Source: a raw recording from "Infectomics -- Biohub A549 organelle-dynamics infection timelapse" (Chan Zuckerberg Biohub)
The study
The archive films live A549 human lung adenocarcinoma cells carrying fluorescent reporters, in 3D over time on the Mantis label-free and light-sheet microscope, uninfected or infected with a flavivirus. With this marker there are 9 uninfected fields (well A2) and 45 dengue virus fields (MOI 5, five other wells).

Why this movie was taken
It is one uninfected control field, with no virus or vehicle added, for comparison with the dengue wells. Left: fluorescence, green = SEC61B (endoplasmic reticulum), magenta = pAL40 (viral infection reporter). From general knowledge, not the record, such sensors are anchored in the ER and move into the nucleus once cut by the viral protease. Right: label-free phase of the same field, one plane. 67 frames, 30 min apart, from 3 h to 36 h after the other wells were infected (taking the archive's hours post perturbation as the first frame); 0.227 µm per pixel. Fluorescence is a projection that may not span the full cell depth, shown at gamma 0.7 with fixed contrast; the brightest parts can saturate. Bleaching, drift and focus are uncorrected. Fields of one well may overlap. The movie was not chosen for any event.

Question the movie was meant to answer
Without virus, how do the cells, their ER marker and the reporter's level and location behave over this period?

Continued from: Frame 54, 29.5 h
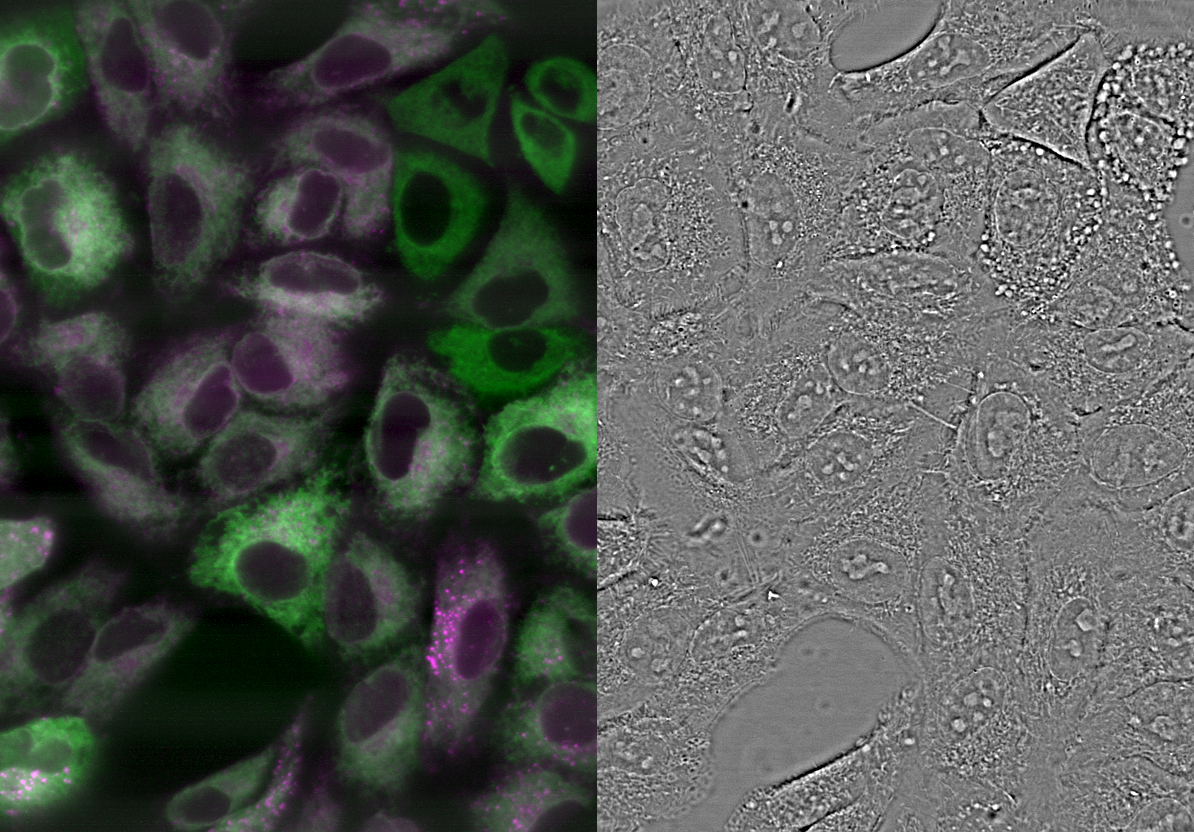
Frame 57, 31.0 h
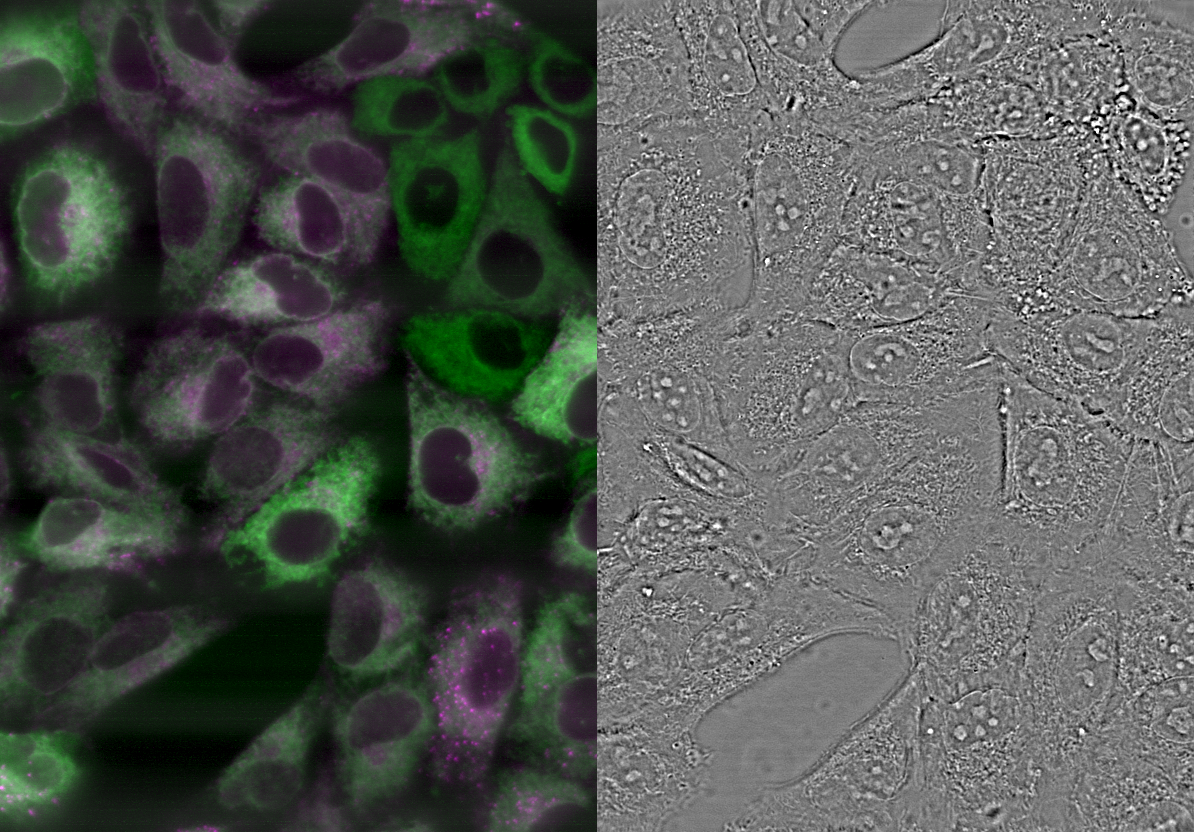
The tense triangular SEC61B-only cell has divided, confirming the earlier suspicion of mitosis. It is small, rounded and heavily blebbed at 30.0 h, and by 30.5 h two daughters have SEC61B-rimmed nuclei. They flatten and largely smooth by 31.0 h, so their blebbing was brief, whereas one daughter of the preceding division still blebs. A strongly expressing cell at the field's margin is compact at 30.0 h and a spread, nucleated cell lies there by 31.0 h; it may have divided out of view, or simply migrated in.

The bright SEC61B cell above the gap withdraws its point from the edge and redirects its ER network inward, while a slender cell on the opposite border flattens and broadens. Nuclei keep reshaping: a central one rounds while its ER-filled notch deepens, which could be an interphase change or a lead-in to mitosis, and an upper-margin one loses its lobes.

The strong expressor's puncta spread along its cytoplasm, but its nucleus gains no sustained pAL40. The lower field's dimming at 30.5 h affects both markers and recovers, so it is probably optical, not reporter loss.

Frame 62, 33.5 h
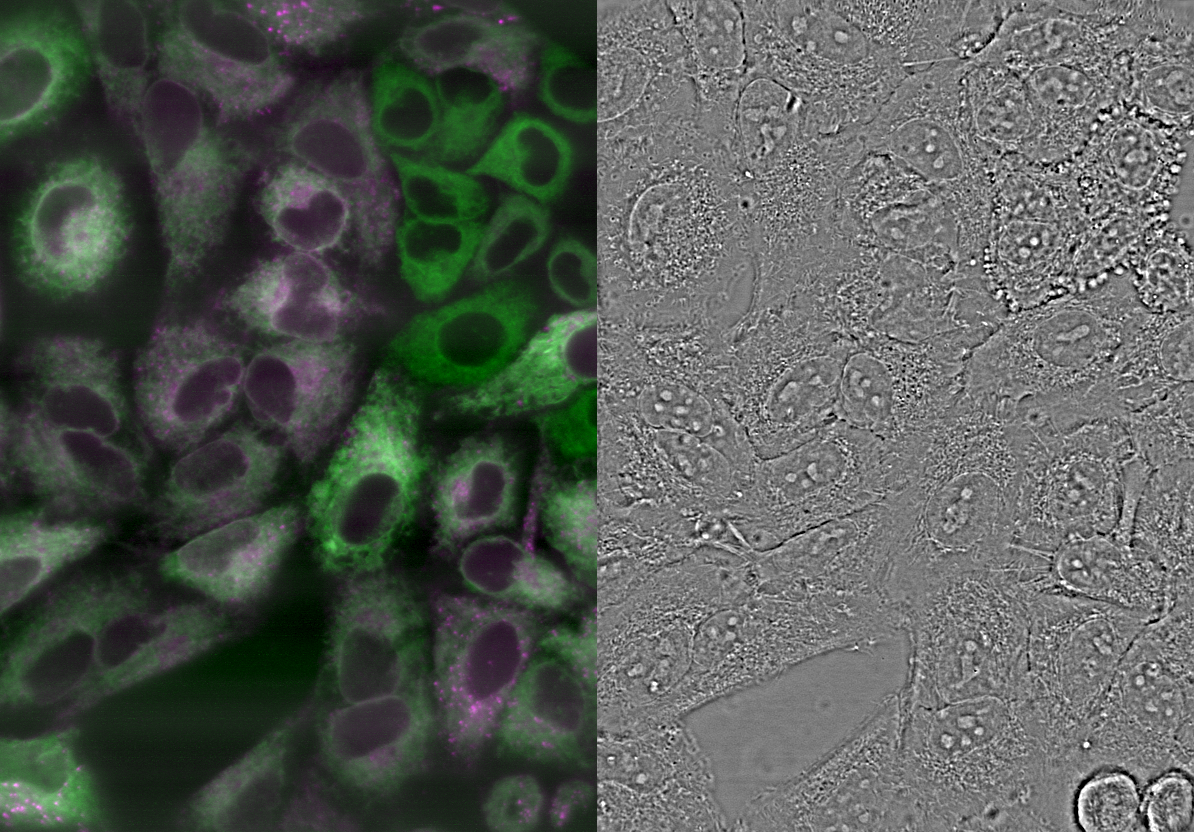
Four more uninfected cells divide, and pAL40 stays mainly cytoplasmic afterward. One SEC61B-only cell is spherical at 31.5 h and two cells by 32.0 h; its paler neighbour rounds at 32.5 h and splits by 33.0 h. A reporter-positive cell beside them is most informative: its nuclear notch becomes a deep ER-filled cleft at 31.5 h, with pAL40 concentrated at its mouth, before the cell rounds and elongates by 32.0 h. That supports centrosome-side envelope invagination in prophase, although two central cells keep deep notches without dividing. Its puncta scatter in mitosis, then regather beside the daughters' SEC61B-rimmed nuclei, probably as microtubule arrays re-form. At the lower margin, a rounded cell becomes a tight pair by 33.5 h.

The bright SEC61B cell leaves the gap edge and moves toward space this mitotic cell vacated, while the strong expressor sends up a thin pAL40-rich process without sustained nuclear gain. The small upper opening closes by 33.0 h; the larger gap persists, its edges straighter, probably under tension.

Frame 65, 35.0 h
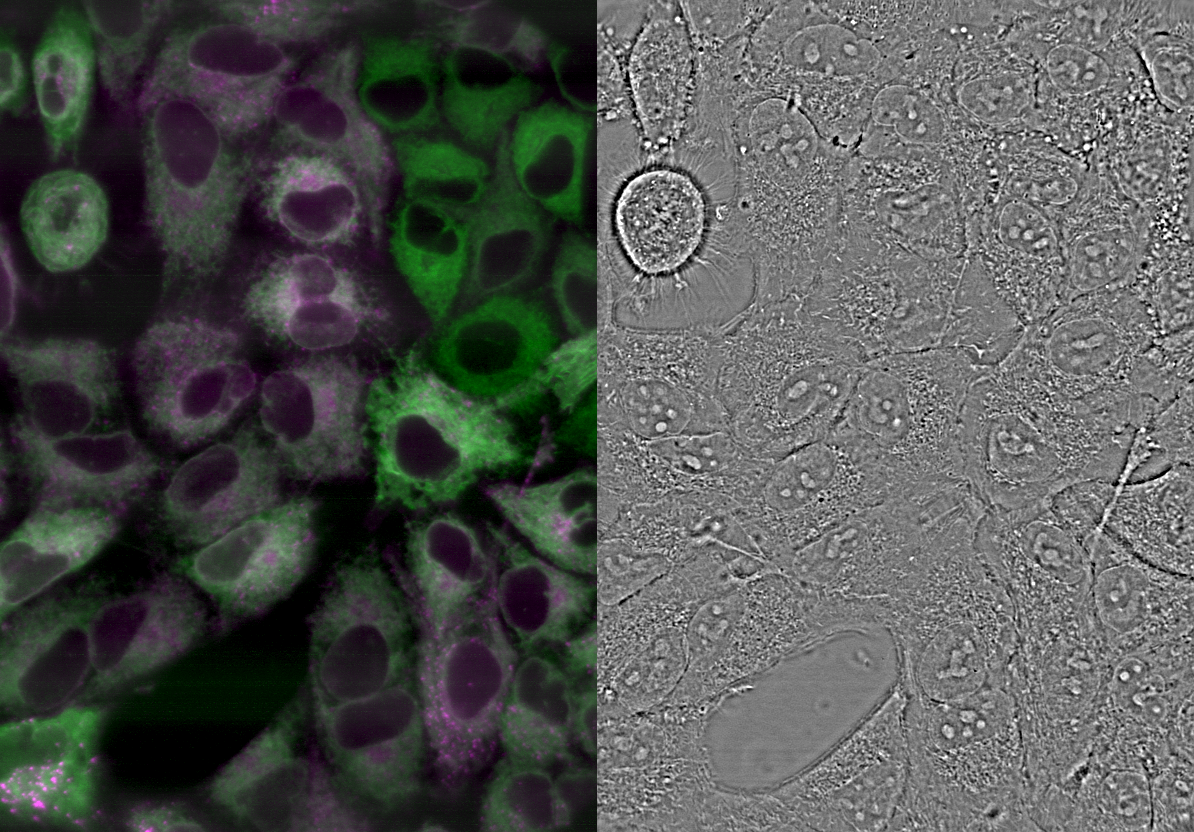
Two more uninfected cells along one side of the island enter mitosis one after the other. The bright SEC61B cell at the margin is spherical at 34.5 h. By 35.0 h two smaller cells with SEC61B-rimmed nuclei lie there, so it has probably divided. Its broad neighbour has carried an ER-filled notch in its nucleus for many hours, so the indentation at 33.5–34.0 h is not itself a sign of mitosis. What changes is that at 34.5 h the ER fans into the nuclear area as branching fingers between two voids, and the nucleus loses its phase outline, which fits late prophase or envelope breakdown. By 35.0 h the cell is a sphere on radiating retraction fibres, its ER around a ring-shaped void, perhaps prometaphase chromosomes seen along the spindle axis. The old notch may have marked the centrosome side, but this case cannot show that folding precedes mitosis.

The tight pair at the lower margin has flattened with rimmed nuclei by 34.0 h, confirming division, and the SEC61B-only cluster loses most of its blebs. The large gap's angular corners fill into a smooth oval, suggesting advancing edges under more even tension.

The bright SEC61B cell fans its ER toward neighbours as its nucleus indents. The strong expressor reaches upward; a tiny pAL40 spot over its nucleus persists, but the nucleus gains no general signal.

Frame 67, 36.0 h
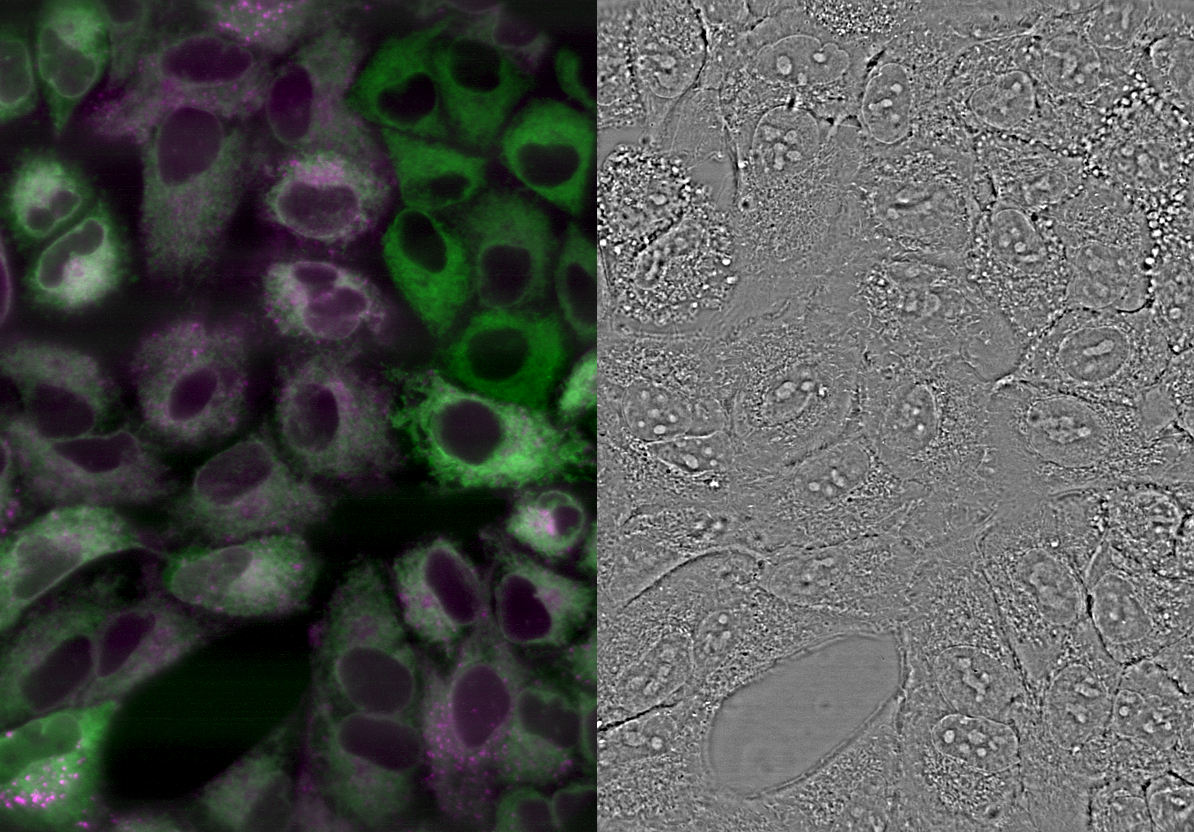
The last mitoses resolve and the reporter remains mainly cytoplasmic. The sphere on retraction fibres is two cells by 35.5 h, confirming mitosis; by 36.0 h both are blebbed, with SEC61B-rimmed, lobed nuclei. At the opposite margin, a cell with a deeply cleft nucleus and pAL40 at the cleft rounds at 35.5 h. A small cell with a rimmed nucleus and tightly gathered pAL40 is there at 36.0 h, probably one daughter, its sister out of view. The nearby thin pAL40-rich process is lost by then.

Clefts still do not predict division alone: the bright SEC61B cell's indented nucleus rounds by 36.0 h without dividing, as its ER withdraws from one side. The large gap holds its smooth oval, about 800 µm².

Over 33 h, these cells cycle, migrate and fill space without sustained nuclear reporter gain. pAL40 over nuclei stays near half its level in the surrounding cytoplasm, in weak and strong expressors alike, whereas SEC61B over the same nuclei is nearer a fifth. Light from ER above or below should affect both markers, so blur explains part of the haze; a small soluble, perhaps untethered, nuclear pool probably adds the rest. This steady ratio is the baseline dengue wells must exceed.

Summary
These uninfected A549 cells turn a loose island at 3.0 h into a nearly confluent sheet at 36.0 h, with bare ground falling from about half the field to about 3%, nearly all in one gap. They do so by dividing, migrating and spreading, with some cells arriving from outside. About 22 divisions are seen, plus a few probable ones at the margin. A burst of five at 8.0–9.5 h stands out; later runs (23.5, 26.0–26.5, 28.5, 32.0–36.0 h) and the pause from 18 to 23 h are no more uneven than chance could give. Each dividing cell rounds or contracts and its ER surrounds a ragged void. SEC61B then rims the daughter nuclei, usually within an hour, as ER membranes rebuild the envelope. Between divisions, cells exchange neighbours and nuclei change shape as cells compact or stretch. By 19.5 h the island has bridged to a cell below. Smooth concave edges suggest actomyosin tension, and the remaining gap narrows to an oval of about 800 µm². Several cells bleb for hours yet keep their ER and nuclei, and no clear death is seen. pAL40 stays mainly cytoplasmic and punctate, as expected for an uncleaved, tethered sensor.

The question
Without virus, location is stable. pAL40 over nuclei holds near half its cytoplasmic level from 3 to 36 h, including after mitosis, and a second field of this well does the same. Fewer than 1% of nuclear readings exceed the cytoplasm, none lastingly. The sensor can respond: in one dengue field of this experiment no measured nucleus exceeds its cytoplasm at 3–4 h, but half do by 9–10 h and most from 10.5 h on. A related ER-anchored reporter likewise showed no nuclear rise in mock cells (PMC9640912). Expression is very uneven: SEC61B-only cells remain reporter-negative throughout and cannot report infection. Their nuclei largely lack the pAL40 haze, and SEC61B over pAL40-cell nuclei is only about a fifth of cytoplasm, so a small soluble nuclear pool probably adds to blur.

Level does not rise. Typical cytoplasmic pAL40 and SEC61B both fall by about half. Because they fall together, bleaching, thinning of spread cells, dilution by division and cell turnover cannot be separated. Field-wide shifts, such as the dip at 30.5 h and the step at 34.0 h, affect both markers and are probably optical. The ER network and envelope marker keep their normal pattern.

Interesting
An ER-filled fold appears or deepens in the nucleus just before several divisions (16.0–16.5, 25.5, 31.5 h); in two of these the nucleus had been smooth within the previous hour. This could be centrosome-side invagination in prophase. I am moderately sure of the association, but some nuclei keep notches for many hours, one from 16.5 to 34.0 h before dividing, and others never divide here. Labelling centrosomes, microtubules and DNA, then perturbing dynein, would test it.

Blebbing persists for hours, most strikingly in SEC61B-only cells (about 12–23 h), and at least one probable blebber later divided. This could reflect high contractility or weak membrane–cortex attachment in one lineage. Survival is well supported; the cause is a guess. Lineage tracking, ROCK or myosin inhibition, and ezrin imaging would help.

pAL40 forms mobile puncta, gathering beside nuclei and scattering in mitosis, and ruffling protrusions hold pAL40 with little SEC61B (13.5–14.0, 24.0 h). Some reporter may therefore leave the ER, perhaps for lysosomes or the cell surface. The puncta are clear, their identity uncertain. LAMP1 colocalisation, surface labelling, bafilomycin and nocodazole would test this, and whether it limits sensor cleavage.

